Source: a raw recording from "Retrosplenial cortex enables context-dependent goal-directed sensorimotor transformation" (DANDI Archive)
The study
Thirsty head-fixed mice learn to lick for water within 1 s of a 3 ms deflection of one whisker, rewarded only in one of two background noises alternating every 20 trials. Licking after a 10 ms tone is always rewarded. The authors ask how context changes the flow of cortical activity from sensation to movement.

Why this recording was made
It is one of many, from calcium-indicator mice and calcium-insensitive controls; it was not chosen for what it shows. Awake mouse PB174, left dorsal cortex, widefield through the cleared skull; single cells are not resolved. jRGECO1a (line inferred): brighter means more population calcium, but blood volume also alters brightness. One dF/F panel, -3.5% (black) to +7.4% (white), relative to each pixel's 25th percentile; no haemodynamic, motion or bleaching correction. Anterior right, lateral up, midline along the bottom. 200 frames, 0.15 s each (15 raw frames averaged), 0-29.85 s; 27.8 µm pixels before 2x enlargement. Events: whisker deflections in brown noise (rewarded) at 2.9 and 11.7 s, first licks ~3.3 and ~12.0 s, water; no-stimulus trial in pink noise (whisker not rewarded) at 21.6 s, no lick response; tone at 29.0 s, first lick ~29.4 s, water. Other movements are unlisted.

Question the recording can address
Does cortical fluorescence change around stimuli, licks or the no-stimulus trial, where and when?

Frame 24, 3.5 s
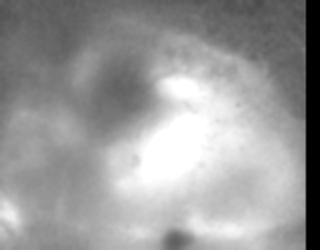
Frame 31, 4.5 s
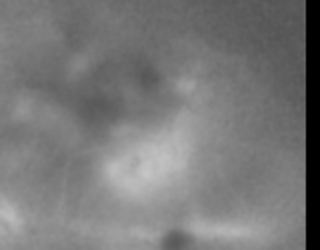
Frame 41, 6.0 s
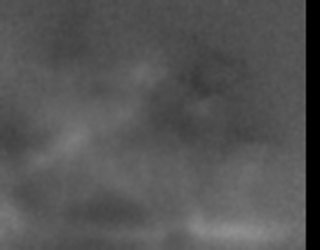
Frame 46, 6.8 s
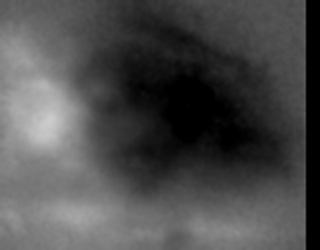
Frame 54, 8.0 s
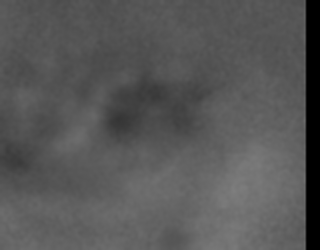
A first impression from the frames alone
A sensory and a medial frontal territory are left out of the lick response and seem to pause together later. Seen: as limb-trunk, face-mouth and frontal cortex rise around licking (3.3-3.5, 12.8, 29.3-29.9 s), the barrel territory stays dim. A less obvious rounded medial frontal area also stays dimmer than its rim. At 23.9 s, with no listed lick, two compact dark patches lie at nearly the same places. Inference: these may be linked whisker sensory and whisker motor territories, disengaged together during licking and sharing spontaneous pauses. Known: barrel and whisker motor cortex are strongly and reciprocally connected. The notes treat only the barrel half. During licks both areas may simply be less recruited, because the barrel part stays near or above its own low reference.

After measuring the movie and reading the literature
Two cortical patches brighten less during licking
When four calcium-imaged mice licked, much of the cortex brightened, but two patches, one in the whisker touch area and one in frontal cortex, usually brightened less than everything around them; whether the two are linked remains unproven.

First, what is missing: no whisker-motor map, whisker video, unit recording or blood correction exists here, and the link between the two areas was significant in only two of five calcium clips.

When this mouse licks, limb-trunk, face and tongue/jaw cortex brightens by several percent. Two territories stay dimmer than their surroundings. To avoid choosing them by eye, I scanned 244 sites with one rule, all four sides brighter, over 11 licks in five clips from four calcium mice. Every site enclosed in at least seven licks fell into two clusters: the barrel field (up to 10 of 11) and a frontal patch (9 of 11). In eight licks the frontal depth was matched by at most one lick-free pseudo-event; one enclosed lick was marginal; PB178's only lick and one of PB174's second clip failed. The single tdTomato lick shows no island, but that clip is dominated by stray light and movement.

'Left out' is too strong. The frontal patch rises at every calcium lick, in this clip to 72-91% of its ring. The barrel field mostly falls from its response to the stimulus, yet remains above its pre-stimulus level in 9 of 11 licks. Both are less recruited; neither is shown to be switched off.

At 23.85 s both places do go dark, without lick-like motion, and the frontal minimum coincides with the lick-time one. But at least five patches are dark then, a posterior one more so. Joint dips number two in this clip, against 0.9 expected. Other calcium clips contain joint-dark frames too, but some follow whisker deflections or form one slow epoch, so shared spontaneous pausing is not established.

Is there a link? Plain global regression gives none. After removing seven regional signals as well, r is 0.33 here, with the only clearly higher sites beside the island; other calcium clips give 0.15-0.27, and the control a nonspecific 0.42. I call this suggestive only. Such coupling is expected: the source paper already analyses pre-stimulus correlations with barrel and whisker-motor seeds, and barrel input supports whisker-motor firing.

Could processing make it? The per-pixel baseline shifts each pixel by a constant and cannot create a lick-minus-before difference; smoothing of 0.8 px is far smaller than the patch; averaging to 0.15 s blurs timing, not position. Choosing a 30 s excerpt limits counts, and scattered light may fill in the hole, exaggerating its apparent rise. Uncorrected blood volume could contribute.

Nearest opened paper: the source itself. What remains is a reproducible frontal island during licking whose identity is untested. Lick-aligned averages with functional mapping would decide.

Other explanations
1. Linked whisker S1/M1 modules disengage together during licking and share pauses (about 10%). For: two co-localised territories at licks; matching place at frame 160; off-lick frames with both compactly dark in 5 of 5 calcium clips, 0 of 1 tdTomato. Against: both usually rise at licks; co-dips here 2 vs 0.9 expected; coupling significant in only 2 of 5 calcium clips. Many joint-dark frames are not spontaneous: PB175 frames 145-161 follow a whisker deflection, and PB178 frames 22-26 follow one.
2. Whisking with licking suppresses superficial whisker motor cortex and dilutes its rise (about 10%). For: layer 2/3 suppression during whisking (PMC5196025, opened). Against: whiskers not tracked; identity unproven.
3. Shared reference: both local contrasts fall when limb/orofacial cortex rises. Explains much of the raw contrast correlation (PB173 0.75 becomes partial 0.18, p=0.48; ring-ring 0.73-0.91); does not remove the main-clip residual.
4. Haemodynamics, motion, optics or local low indicator (about 15%). For: uncorrected signal, only one tdTomato lick and that clip full of stray light and movement, vessels near the patch in PB173. Against: dF/F normalises brightness; the island appears within a frame or two of the rise and in register across mice.

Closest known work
Nearest opened: PMC13313688 (passages): same data, wS1 and wM1/2 spontaneous correlations; what is left is the enclosed frontal island at lick time.
PMC8285666 (opened, passages): widefield in a delayed whisker-lick task; broad activation, with orofacial suppression after the whisker stimulus; different place and phase.
PMC6859494 (opened, passages): wS1 encodes the cue, not lick direction, tjM1 encodes licking; fits weak barrel recruitment; no frontal hole described.
PMC5196025 (opened, passages): wM1 layer 2/3 suppressed during whisking and wM1 hyperpolarised when wS1 is inactivated; unit level, not licking.
PMC5938399 (not opened, abstract): wS1 to wM1/2 axons. 
PMC5328594 (not opened, abstract): spontaneous mesoscale motifs.

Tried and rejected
Plain global-regressed seed maps: barrel-frontal r near 0 (positive check: same maps recover barrel-wS2, 0.28-0.71 in calcium clips). Raw contrast correlation (0.39 main; 0 to 0.75 others) rejected as sole evidence because rings share activity. wS2 seed: r=0.16, p=0.16 in main. Joint-dip counts elsewhere exceed chance in PB173 (17 vs 3.4), PB175 (6 vs 0.7) and PB178 (3 vs 1.0), are 0 vs 0.4 in PB174 second clip, but fall in a few slow epochs or after deflections, so are not independent events. PB173 partial test used only 45 frames, so is weak. Locating wM1 from first post-deflection frames: too coarse at 0.15 s. The frontal centre was chosen from this movie; the 244-site scan and other clips are the independent check, though the scan's offsets also came from this patch. Lick-free tdTomato performance for several licks, whisker mapping and unit recording could not be run.

